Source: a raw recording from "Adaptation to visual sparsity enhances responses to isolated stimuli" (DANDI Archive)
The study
The authors image genetically targeted neurons of the motion-vision pathways in the optic lobe of living, head-fixed Drosophila viewing light and dark patterns, and ask whether and how these neurons adapt to stimulus sparsity, that is, whether contrast changes are rare and isolated or dense.

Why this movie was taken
It is one recording of many, across several cell types of the ON (brightening) and OFF (darkening) pathways, and was not chosen for what it shows. L3 lamina neurons, postsynaptic to photoreceptors, express GCaMP6f (brighter = more calcium) in a female 2-7 days old. One optical plane. Top: fluorescence, background subtracted, fixed contrast. Bottom: change from each pixel's median in this clip (grey none, white brighter, black dimmer). The clip covers 0 to 59.69 s, starting 0.5 min into a 15 min recording; 195 frames, each averaging 4 raw frames, about 0.31 s apart at the stated 13 frames/s (the file also carries a conflicting rate of 3). Averaging and smoothing hide faster or finer changes. Stimuli and their times are not recorded, nor is the scale. Speckle is photon noise; paired black and white edges may be tissue motion, faint stripes stray stimulus light. Bleaching was not corrected. The picture may be rotated or mirrored.

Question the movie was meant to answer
Does calcium in L3 neurons change during visual stimulation, and if so where, when and in which direction?

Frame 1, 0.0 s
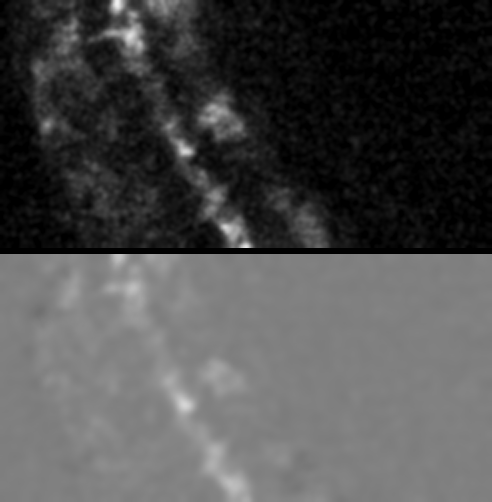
L3 neurons are lamina cells that carry luminance information from photoreceptors into the motion pathways. Each sends an axon from its lamina cartridge to a terminal in medulla layer M3, one per visual column. Photoreceptors release histamine in light, which opens chloride channels and hyperpolarizes L3. From other work, darkening relieves that inhibition, so L3 depolarizes, calcium enters its terminal and transmitter release onto targets such as Tm9 rises. L3 calcium also stays partly sustained, reporting how dark the scene is as well as how it changes. The experiment asks whether such signals depend on how sparse contrast changes are.

Here the GCaMP6f-bearing L3 terminals probably form the beaded oblique row, with each swelling at or near one column's terminal; the thin side process near its upper end may be an incoming axon. The dimmer clumps alongside and the diffuse patches on the other side cannot be assigned with confidence.

The row now sits above its clip median along most of its length, unevenly, and the nearer clump is slightly raised. Calcium is therefore probably elevated across many columns together, as darkening would cause. But with no stimulus record, and with bleaching uncorrected, early brightness alone does not prove a response.

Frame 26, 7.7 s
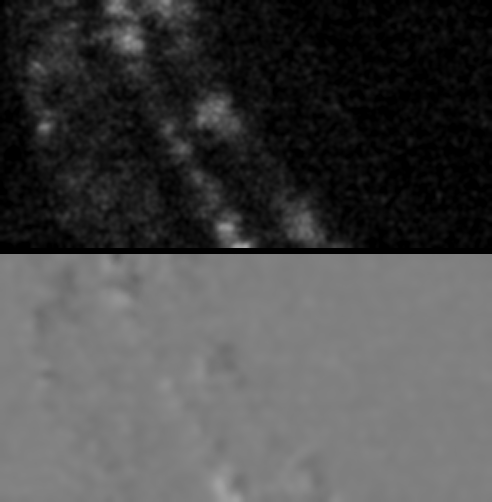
L3 terminals along the row lose calcium, most of it within the first 1.2 s. The row falls from well above its clip median to only slightly above it, and most of it then drifts close to the median by about 6 s. The end at the field's lower edge stays raised longest, with a small excess still there at 6.5 s.

The early drop is probably a real calcium decrease: it is too abrupt for bleaching, and the neighbouring clump fades much less over the same second. This strengthens the earlier reading that the row began elevated. Renewed light would hyperpolarize L3 through histamine, closing voltage-gated calcium channels while pumps clear the terminal, but without stimulus times the cause is a guess.

The slower decline could equally reflect bleaching or L3's sustained component relaxing. By 7.7 s the tissue has shifted, with paired edges around several structures and the side process blurred, so the remaining local differences there are not safely calcium.

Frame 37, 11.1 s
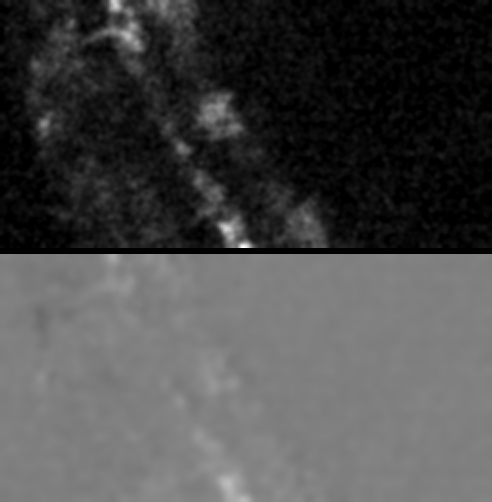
L3 terminals near the field's lower edge begin a new calcium rise, after a period in which only the upper end had stood out. From about 8.6 s the upper end, with a fainter change in its side process, rises above its median and stays raised to 10.5 s, while the lower row stays close to median. At 10.8 s the lower half is still at rest; by 11.1 s, 0.3 s later, it has brightened, most strongly near the field's lower edge, and the upper end has eased back.

Because each L3 terminal serves one visual column, a rise starting at one end would fit darkening that reaches different parts of visual space in turn, relieving histamine inhibition locally, unlike the row-wide elevation at the start. That remains a guess without stimulus times.

The lower rise is the better candidate for calcium: it lacks paired dark edges and spans several swellings, though only its onset is seen. The upper excess is doubtful, since it roughly returns the topmost swelling to the level it held at 4 to 5 s, after a dip when the tissue shifted at 7.7 s; refocusing could account for it. The nearer clump is only faintly raised.

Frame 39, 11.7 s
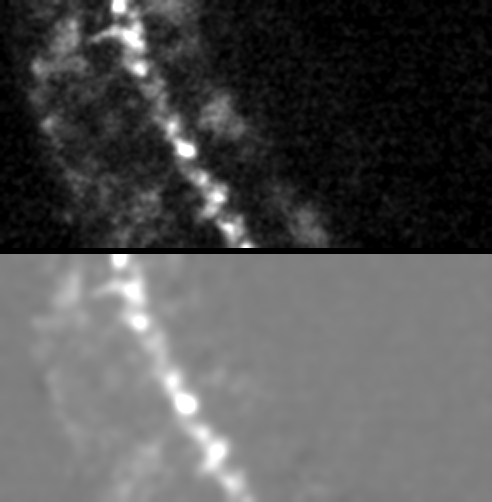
L3 terminals now fire a strong calcium rise in sequence along the row. By 11.4 s the lower half is far above its median while the upper end is barely raised; by 11.7 s the upper swellings and side process have flared too, as several lower swellings begin to dim. The nearer clump hardly changes, so this is calcium rather than refocusing or bleaching, which strengthens the earlier case for the lower rise.

Neighbouring terminals sample neighbouring points in space, so a dark edge crossing the eye would probably release their photoreceptors' histamine inhibition one after another; a single full-field darkening fits the delay less well. The early dimming suggests that a transient component is already relaxing or that light is returning.

The diffuse patches brighten in the same order: the lower one by 11.4 s, with a faint thread toward the row, and the upper one by 11.7 s. They are therefore probably L3 axons or branches feeding those columns, although I had left them unassigned.

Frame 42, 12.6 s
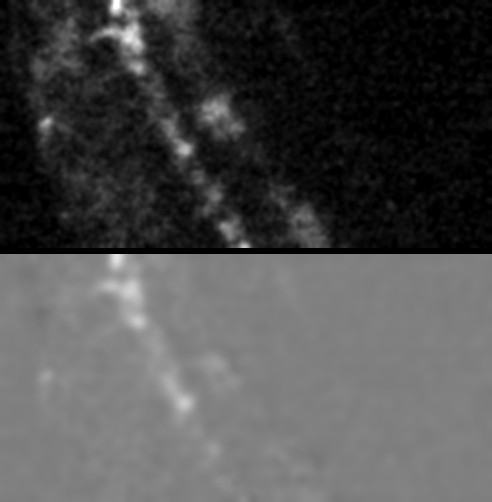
L3 terminals now clear their calcium in roughly the order they gained it. The lower half loses most of its excess by 12.0 s and is nearly at its median by 12.6 s. The bright middle swelling declines more gradually, reaching half its peak excess only at about 12.5 s, and the upper end with its side process follows at 12.7 to 12.8 s, so it is dimming but still clearly raised. This matching order supports the idea of a dark feature passing across neighbouring columns: as light returned to each, histamine would hyperpolarize L3, closing calcium channels while pumps emptied the terminal. A transient component relaxing after staggered onsets would look similar, and GCaMP6f's own decay stretches the fall.

The lower diffuse patch drops mostly by 12.0 s; the upper one has lost about half its excess then and is near its median by 12.3 s, well before the adjacent upper terminals. Thin axons may clear calcium faster, but the mismatch weakens my link between patches and columns. A small spot beyond them is raised at 12.0 to 12.3 s, perhaps calcium or tissue entering focus. The nearer clump stays slightly raised as the row falls, so it does not follow these terminals.

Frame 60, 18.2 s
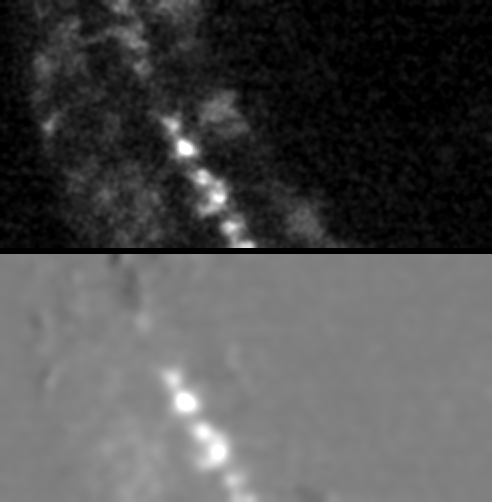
L3 terminals finish clearing calcium, rest, then fire again from the field's lower edge. The upper end loses most of its excess by 14.5 s, and the whole row lies close to its median from 15.4 to 17.2 s. Pumps have therefore probably restored a low resting level, with histamine perhaps holding L3 hyperpolarized in steady light.

The lowest terminals rise first, by 17.8 s, while the middle swelling is still at rest. By 18.2 s the swellings from there up to and including the middle one have flared and the lowest have stopped rising, while the upper end stays at or slightly below its median. The rise is therefore already travelling upward, as in the sweep at 11.1 to 11.7 s, so darkening has probably again reached the lower columns first. Whether the upper columns follow is not yet visible.

The lower diffuse patch roughly doubles in brightness at 17.8 s with the lowest terminals, partly restoring my patch-to-column link. The nearer clump has drifted back to its median and does not join. Slight tissue shift, seen as edges around other structures, may explain the upper dimming, so inhibition there is uncertain; it cannot explain the strong lower rise.

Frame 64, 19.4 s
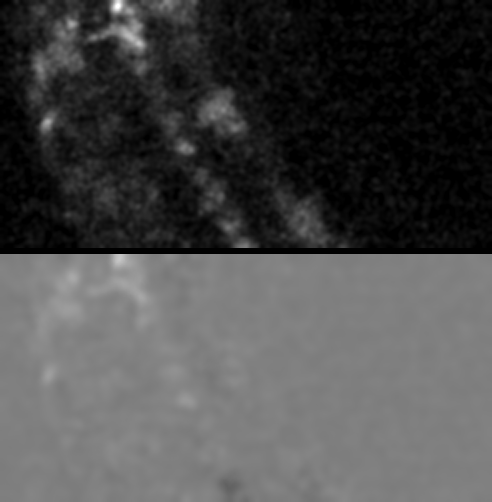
L3 terminals pass the calcium rise up the row again, answering whether the upper columns follow. At 18.5 s the lower terminals are already dimming while the next swelling above them flares; by 18.8 s the upper end and side process are at their brightest, though weaker than at 11.7 s. Most of the row is near its median by 19.4 s, leaving a small upper excess. The repeated order favours a dark feature crossing neighbouring columns, with returning light restoring histamine inhibition behind it, although transient L3 responses with staggered onsets remain possible.

The middle swelling again outlasts those below it, as expected from its place in the sequence. The lower diffuse patch loses its excess by 18.5 s as the upper one rises, so the patches probably do belong to the L3 axons or branches of these columns.

The nearer clump dips slightly at 18.5 to 19.1 s, then recovers. A dip nearly as large had occurred at 17.5 s, before these terminals fired, and the tissue is shifting, so a small focus change is likelier than an opposite-signed calcium change.

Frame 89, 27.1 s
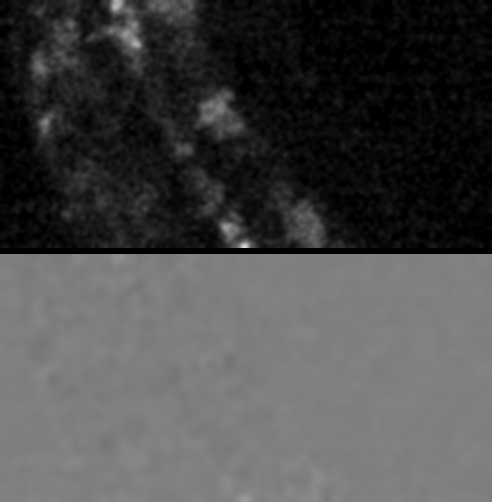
L3 terminals return to rest and stay quiet for about six seconds. The upper end and side process lose their remaining excess between 19.4 and 20.6 s, and no new wave crosses the row afterwards. Pumps have probably restored resting calcium, with photoreceptor histamine perhaps keeping L3 hyperpolarized in steady light. The silence also argues against a spontaneous rhythm at the roughly 7 s spacing of the two sweeps.

The lowest terminals, which fired first, sit about a quarter below their median from 19.4 to about 22.5 s, then climb back only gradually, regaining it around 26.5 s. The swellings just above them barely dip. This could be a real undershoot, as returning light overshoots the hyperpolarization or closes calcium channels more fully, but it is long for that and confined to one place. Recovery rules out simple bleaching, and a small focus shift remains possible. The faint excess near the lower edge at 27.1 s could start another rise, but one frame cannot show it.

The small spot beyond the patches was raised again at 19.4 s and fades by 20.6 s; repeating late in both sweeps makes calcium likelier than refocusing. The nearer clump only flickers.

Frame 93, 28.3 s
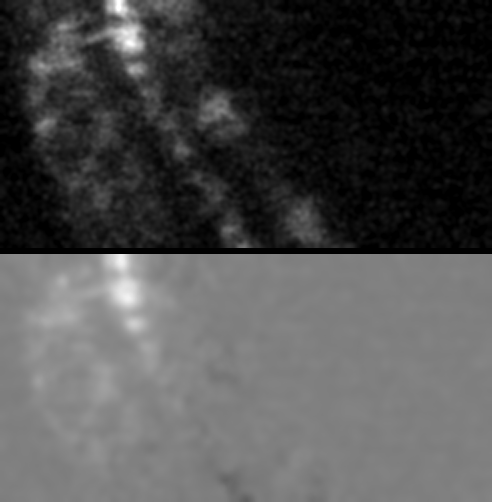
L3 terminals at the upper end start a new calcium rise, this time without the lower row firing first. Within about 0.3 s, between 28.0 and 28.3 s, the upper swellings and side process flare and the rise tapers off toward the middle swellings. The terminals near the field's lower edge sit below their median, so the faint excess there at 27.1 s did not herald a wave.

Local darkening probably released these upper columns from histamine inhibition, perhaps from a feature moving the opposite way to the earlier sweeps or confined to their part of visual space. Only the onset is visible, so spread down the row is untested.

The diffuse tissue toward which the side process points brightens by 28.0 s, before the row, and the excess then spreads over a wider area. It may contain L3 axons or other columns reached earlier, though tissue movement could contribute.

A small dip at 27.4 to 27.7 s runs along most of the row, not just the upper end. Brightening before the dark feature could hyperpolarize L3, but a shared dip with no order to it may equally be a focus shift.

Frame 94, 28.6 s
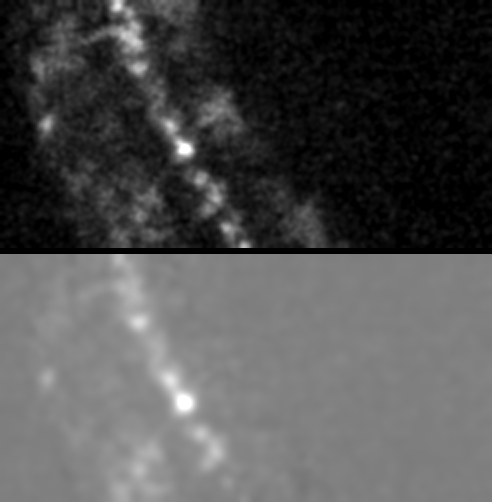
L3 terminals now pass the calcium rise down the row, opposite to the two earlier sweeps. Within 0.3 s the upper swellings and side process lose much of their excess, the middle swelling becomes brightest, and the swellings just below it rise. The terminals nearest the field's lower edge recover from below their median to about its level, so the wave has probably not fully reached them.

This rules out a response confined to the upper columns. A dark feature moving the other way through visual space would probably release L3 from histamine inhibition in this reversed order. Reversal also argues against a fixed gradient of response delays along the row, though without stimulus times the cause remains a guess.

The diffuse tissue reverses too: its upper part fades as the lower patch brightens, slightly ahead of the lowest terminals. That supports the patches being active L3 processes, but their lead suggests they may serve somewhat different columns from the terminals beside them. The small spot beyond them is raised again, and the nearer clump barely changes.

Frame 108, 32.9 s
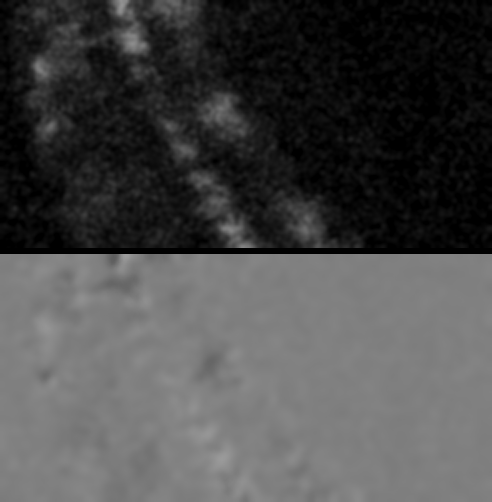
L3 terminals finish the downward wave, then enter a longer, row-wide calcium elevation. The lowest terminals flare by 28.9 s as the upper end fades, completing the reversed sweep, and most of the row dips slightly at 29.2 s. By 29.5 s the whole row and side process rise again together, most strongly just below the middle swelling by 30.2 s. Through 32.3 s the lower swellings keep about three quarters or more of their excess, while one upper swelling loses about 70%; the whole row then collapses to about median by 32.9 s.

The near-simultaneous rise fits darkening across all these columns, perhaps a dark screen between stimuli. The slow decline would be L3's sustained component relaxing while histamine stays low; returning light would then restore inhibition and end it abruptly. The fall at the start could be the end of a similar period, but it was weak just below the middle swelling, so the tail of a brief wave fits at least as well. Tissue shifts at 32.9 s, but the clumps dim only slightly, so focus loss cannot explain the collapse.

The diffuse patches jump at 29.5 s nearly as strongly as during the sweeps, then relax within about two seconds while the lower terminals hold. L3 axons with a more transient calcium signal would fit that. The small spot follows the row.

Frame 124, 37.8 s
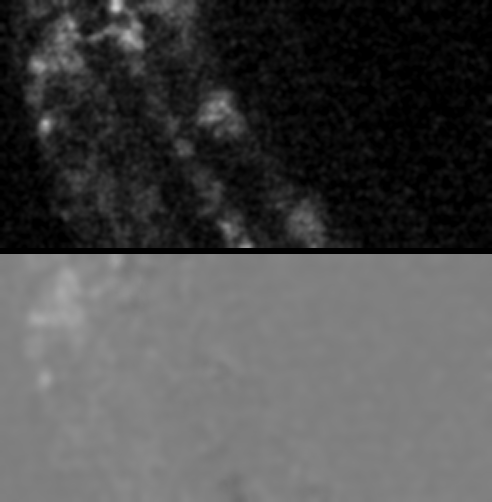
L3 terminals rest for about four seconds, and then the diffuse tissue that the side process points toward becomes active before the row does. The lower terminals lose their last small excess by 33.8 s, and no wave crosses the row through 36.9 s. This fits low resting calcium, probably with photoreceptor histamine holding L3 hyperpolarized in light. The middle and upper terminals and the lower diffuse patch sit about a quarter to two fifths below median for most of the rest, recovering from about 36.6 s, while the nearer clump falls only about 15%. Sideways movement alone does not account for this, so a true undershoot after the long elevation is possible, but the clump's dip means a focus change may contribute.

By 37.8 s the diffuse tissue is broadly raised, as is a compact spot farther along its margin, while the upper row and side process are only faintly up and the lowest terminals slightly down. The same tissue led the downward sweep at 28.0 s, so darkening may again be reaching its columns first. The side process and other fine structures also sharpened, so refocusing probably contributes, although the weak change in the equally sharpened row suggests some calcium rise. Whether a sweep follows is not yet visible.

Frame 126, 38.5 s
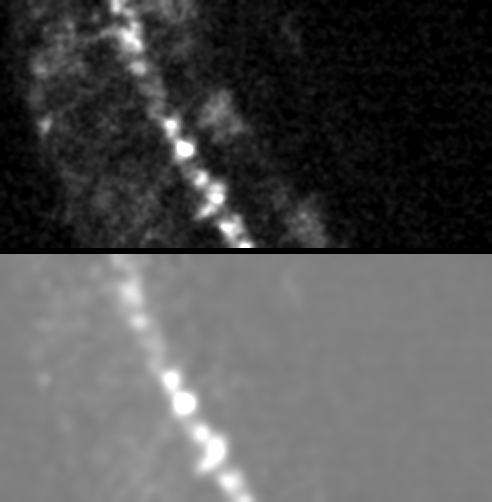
L3 terminals pass a calcium rise down the row again, confirming that the diffuse tissue's activity at 37.8 s preceded a sweep. By 38.2 s the upper swellings and side process have flared, tapering off toward the middle swellings. By 38.5 s the middle and lower terminals are strongly raised to the field's lower edge, while the side process has largely faded and the upper end keeps a smaller excess. The nearer clump barely changes, so refocusing cannot explain this.

A dark feature crossing these columns in the same direction as at 28 s would probably release L3 from histamine inhibition in this order. The lower end is recruited sooner this time, perhaps because the feature is faster or wider.

The lower diffuse patch rises by 38.2 s and fades as its neighbouring terminals flare. Because the patches also ran early in the upward sweeps, faster calcium handling in L3 axons now fits better than my suggestion that they serve different columns, though their identity remains unconfirmed.

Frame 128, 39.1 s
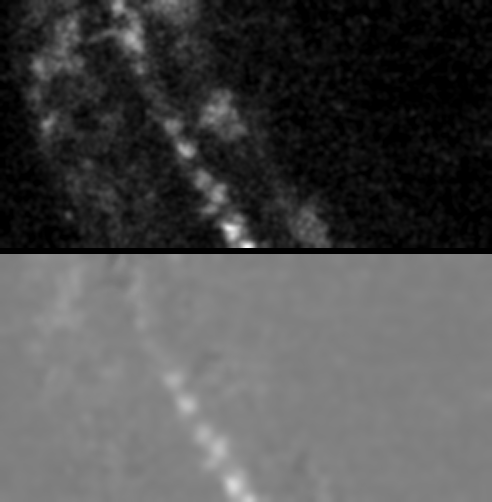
L3 terminals now clear their calcium from the upper end downward, the same order in which they gained it. By 38.8 s the upper swellings keep only a modest excess and the middle terminals have begun to fall, while those at the field's lower edge hold or rise slightly. By 39.1 s the middle swelling has lost most of its excess and the lowest terminals are the most raised.

In the upward sweeps the lower terminals cleared first, so the clearing order reverses with the sweep and cannot come only from slow calcium handling at one end. Returning light behind a moving dark feature would probably restore histamine inhibition column by column, although transient responses with staggered onsets would look similar.

The diffuse tissue beyond the side process stays faintly raised, but slight tissue movement at 39.1 s makes this uncertain. No row-wide elevation like that at 30.2 s has appeared yet.

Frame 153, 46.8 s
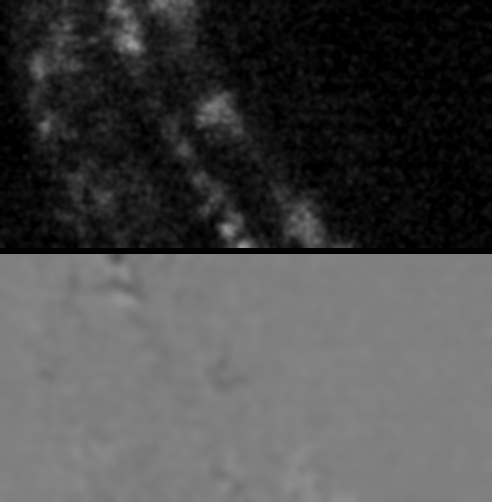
L3 terminals finish clearing calcium and then rest for over six seconds. The lower terminals, last to fire in the downward sweep, fall from strongly raised at 39.1 s to about their median by 40.3 s, and no wave crosses the row through 46.8 s. Pumps have probably restored resting calcium, with histamine perhaps holding L3 hyperpolarized in steady light.

No row-wide elevation follows this sweep, unlike the one that peaked around 30.2 s. That elevation was therefore not an automatic rebound after a downward sweep, which favours a separate darkening.

The diffuse tissue beyond the side process stays faintly raised at 40.3 s and fades by 41.5 s. It led the row yet outlasts it, so the faster calcium handling I suggested does not explain this part, though focus may contribute.

The topmost terminals sit roughly a quarter below their median from about 42 s and have not recovered by 46.8 s, when tissue shift also produces paired edges there. A brief undershoot in the columns that fired first should have recovered by now, so slow focus drift or bleaching is at least as likely.

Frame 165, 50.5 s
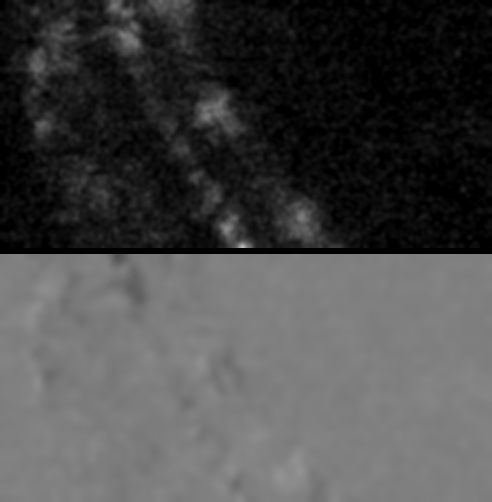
L3 terminals stay at rest throughout, making about ten seconds without a wave since the last downward sweep cleared at 40.3 s, the longest quiet stretch so far. The row remains near or below its median, consistent with low resting calcium while photoreceptor histamine probably keeps L3 hyperpolarized in steady light. The lack of activity weakens the idea of a regular internal rhythm and fits activity that depends on a stimulus, though stimulus times are unknown.

The lowest terminals dip about a quarter below median from around 47.4 to 50.2 s, as far as they did after the second upward sweep. This time no wave came just before, so such a dip need not be an undershoot driven by returning light; slow focus change is a simpler cause. At 50.5 s the outer margin of the diffuse tissue beyond the side process looks brighter but its interior dimmer, with paired edges there, on the upper row and on the clumps. Sideways tissue shift explains this better than the calcium rise that preceded both downward sweeps, and no terminal has yet begun a clear rise.

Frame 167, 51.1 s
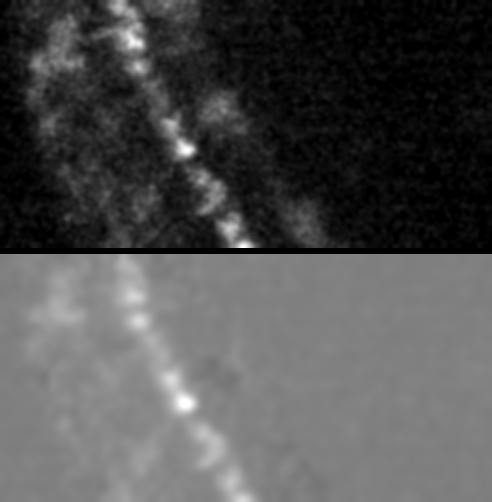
L3 terminals end their long rest with a third upward calcium sweep. By 50.8 s the row has flared from the field's lower edge to just above the middle swelling, while the upper end stays below its median. By 51.1 s the upper swellings have risen strongly and the middle one is brightest, as the lowest terminals begin to lose calcium. The swellings just below the middle one reach only about half, or less, of the excess they had in the earlier upward sweeps. The nearer clump barely changes, so refocusing cannot explain the wave. A dark feature has probably crossed these columns in the original direction again, releasing histamine inhibition one column after another. Direction has now switched twice, which fits an external stimulus better than a fixed delay or internal wave.

The diffuse patches join in the same order, the lower by 50.8 s and the tissue beyond the side process by 51.1 s. That tissue led the downward sweeps and now follows, as expected if it holds L3 processes serving columns near or beyond the upper end. It was still at its median at 50.8 s.

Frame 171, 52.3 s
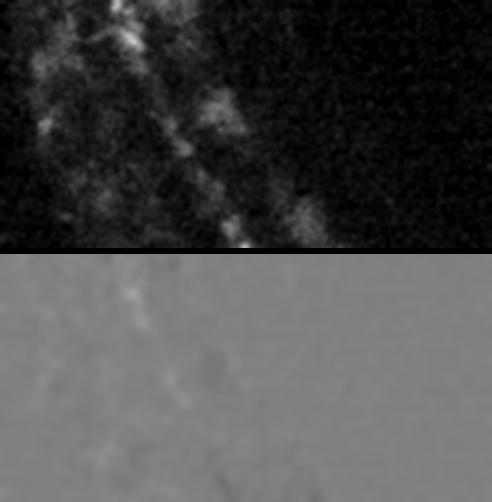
L3 terminals clear their calcium from the field's lower edge upward, completing the third upward sweep. By 51.4 s the lower row has lost most of its excess while the upper swellings and side process peak. By 51.7 s the lowest terminals are near their median, and by 52.3 s only a faint upper and middle excess remains. Returning light behind a dark feature would probably restore histamine inhibition in this order, though transient responses with staggered onsets remain possible. Any undershoot in the lowest terminals is too slight to separate from tissue movement.

The diffuse tissue beyond the side process is already fading at 51.4 s, before the upper terminals. This weakens my suggestion that it serves columns beyond the upper end, which should respond later, and again fits faster calcium handling in L3 axons.

The small spot along its margin lights up from 51.4 to 52.0 s, late as in both earlier upward sweeps, making calcium likelier than refocusing; whether it belongs to a later column is unknown.

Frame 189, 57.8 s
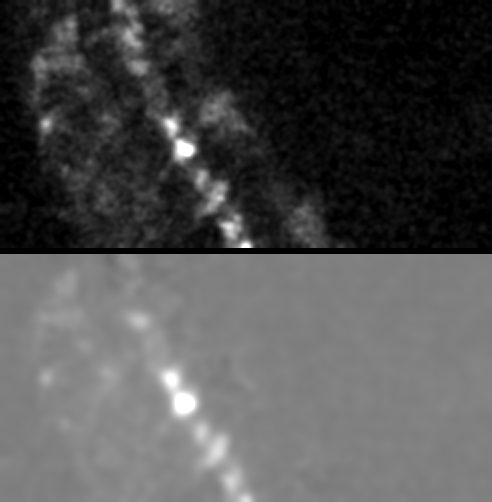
L3 terminals finish clearing calcium, rest for about three seconds, then begin a fourth upward sweep. The last upper excess is gone by 54.2 s, and the row stays at or below its median through 56.9 s, probably with photoreceptor histamine keeping L3 hyperpolarized; the lowest terminals have dipped about a quarter below it by then, before anything fires.

The lowest terminals rise first, by 57.2 s, with the middle swelling still at rest. By 57.5 s the row from the field's lower edge nearly to the middle swelling has flared, and by 57.8 s the middle swelling and the one above it are brightest while the lower terminals are already losing calcium. The upper end has barely begun to rise and the side process not at all. The nearer clump barely changes, so this is calcium.

A dark feature has probably crossed these columns in the original direction, releasing histamine inhibition one column after another.

The diffuse patches follow the same order: the lower one rises with the lowest terminals from 57.2 s and peaks at 57.5 s, and the tissue beyond the side process begins to rise at 57.8 s, slightly ahead of the topmost terminals.

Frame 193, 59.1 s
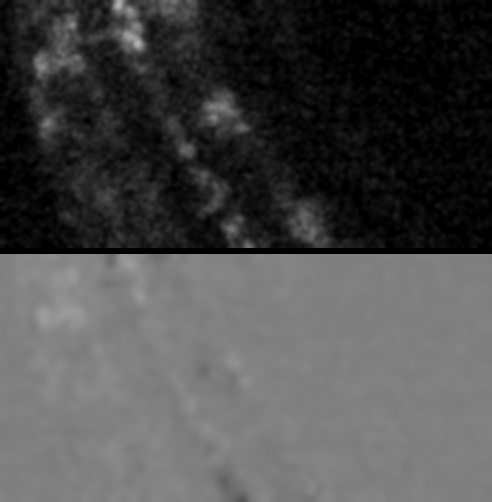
L3 terminals complete the fourth upward calcium sweep. By 58.2 s the upper swellings and side process flare while the lower terminals have already lost most of their excess; the row then clears from the field's lower edge upward, leaving only a faint upper excess by 58.8 to 59.1 s. A dark feature has probably crossed in the original direction, with returning light restoring histamine inhibition behind it. Two upward sweeps about 6.6 s apart also occurred at 11 and 18 s, and this pair has the same spacing, so the pairing fits a programmed stimulus, although its timing is unrecorded.

The diffuse tissue beyond the side process peaks with the upper terminals at 58.2 s and then fades more slowly than they do, so it keeps a modest excess at 59.1 s. The nearer clump dips as the upper terminals flare, but it had dipped as far at 56.3 s with the row at rest, so a focus shift is likelier than an opposite-signed response. The lowest terminals lie below median by 59.1 s, but no lower than just before this sweep, so they have returned to their recent resting level rather than clearly undershot it.

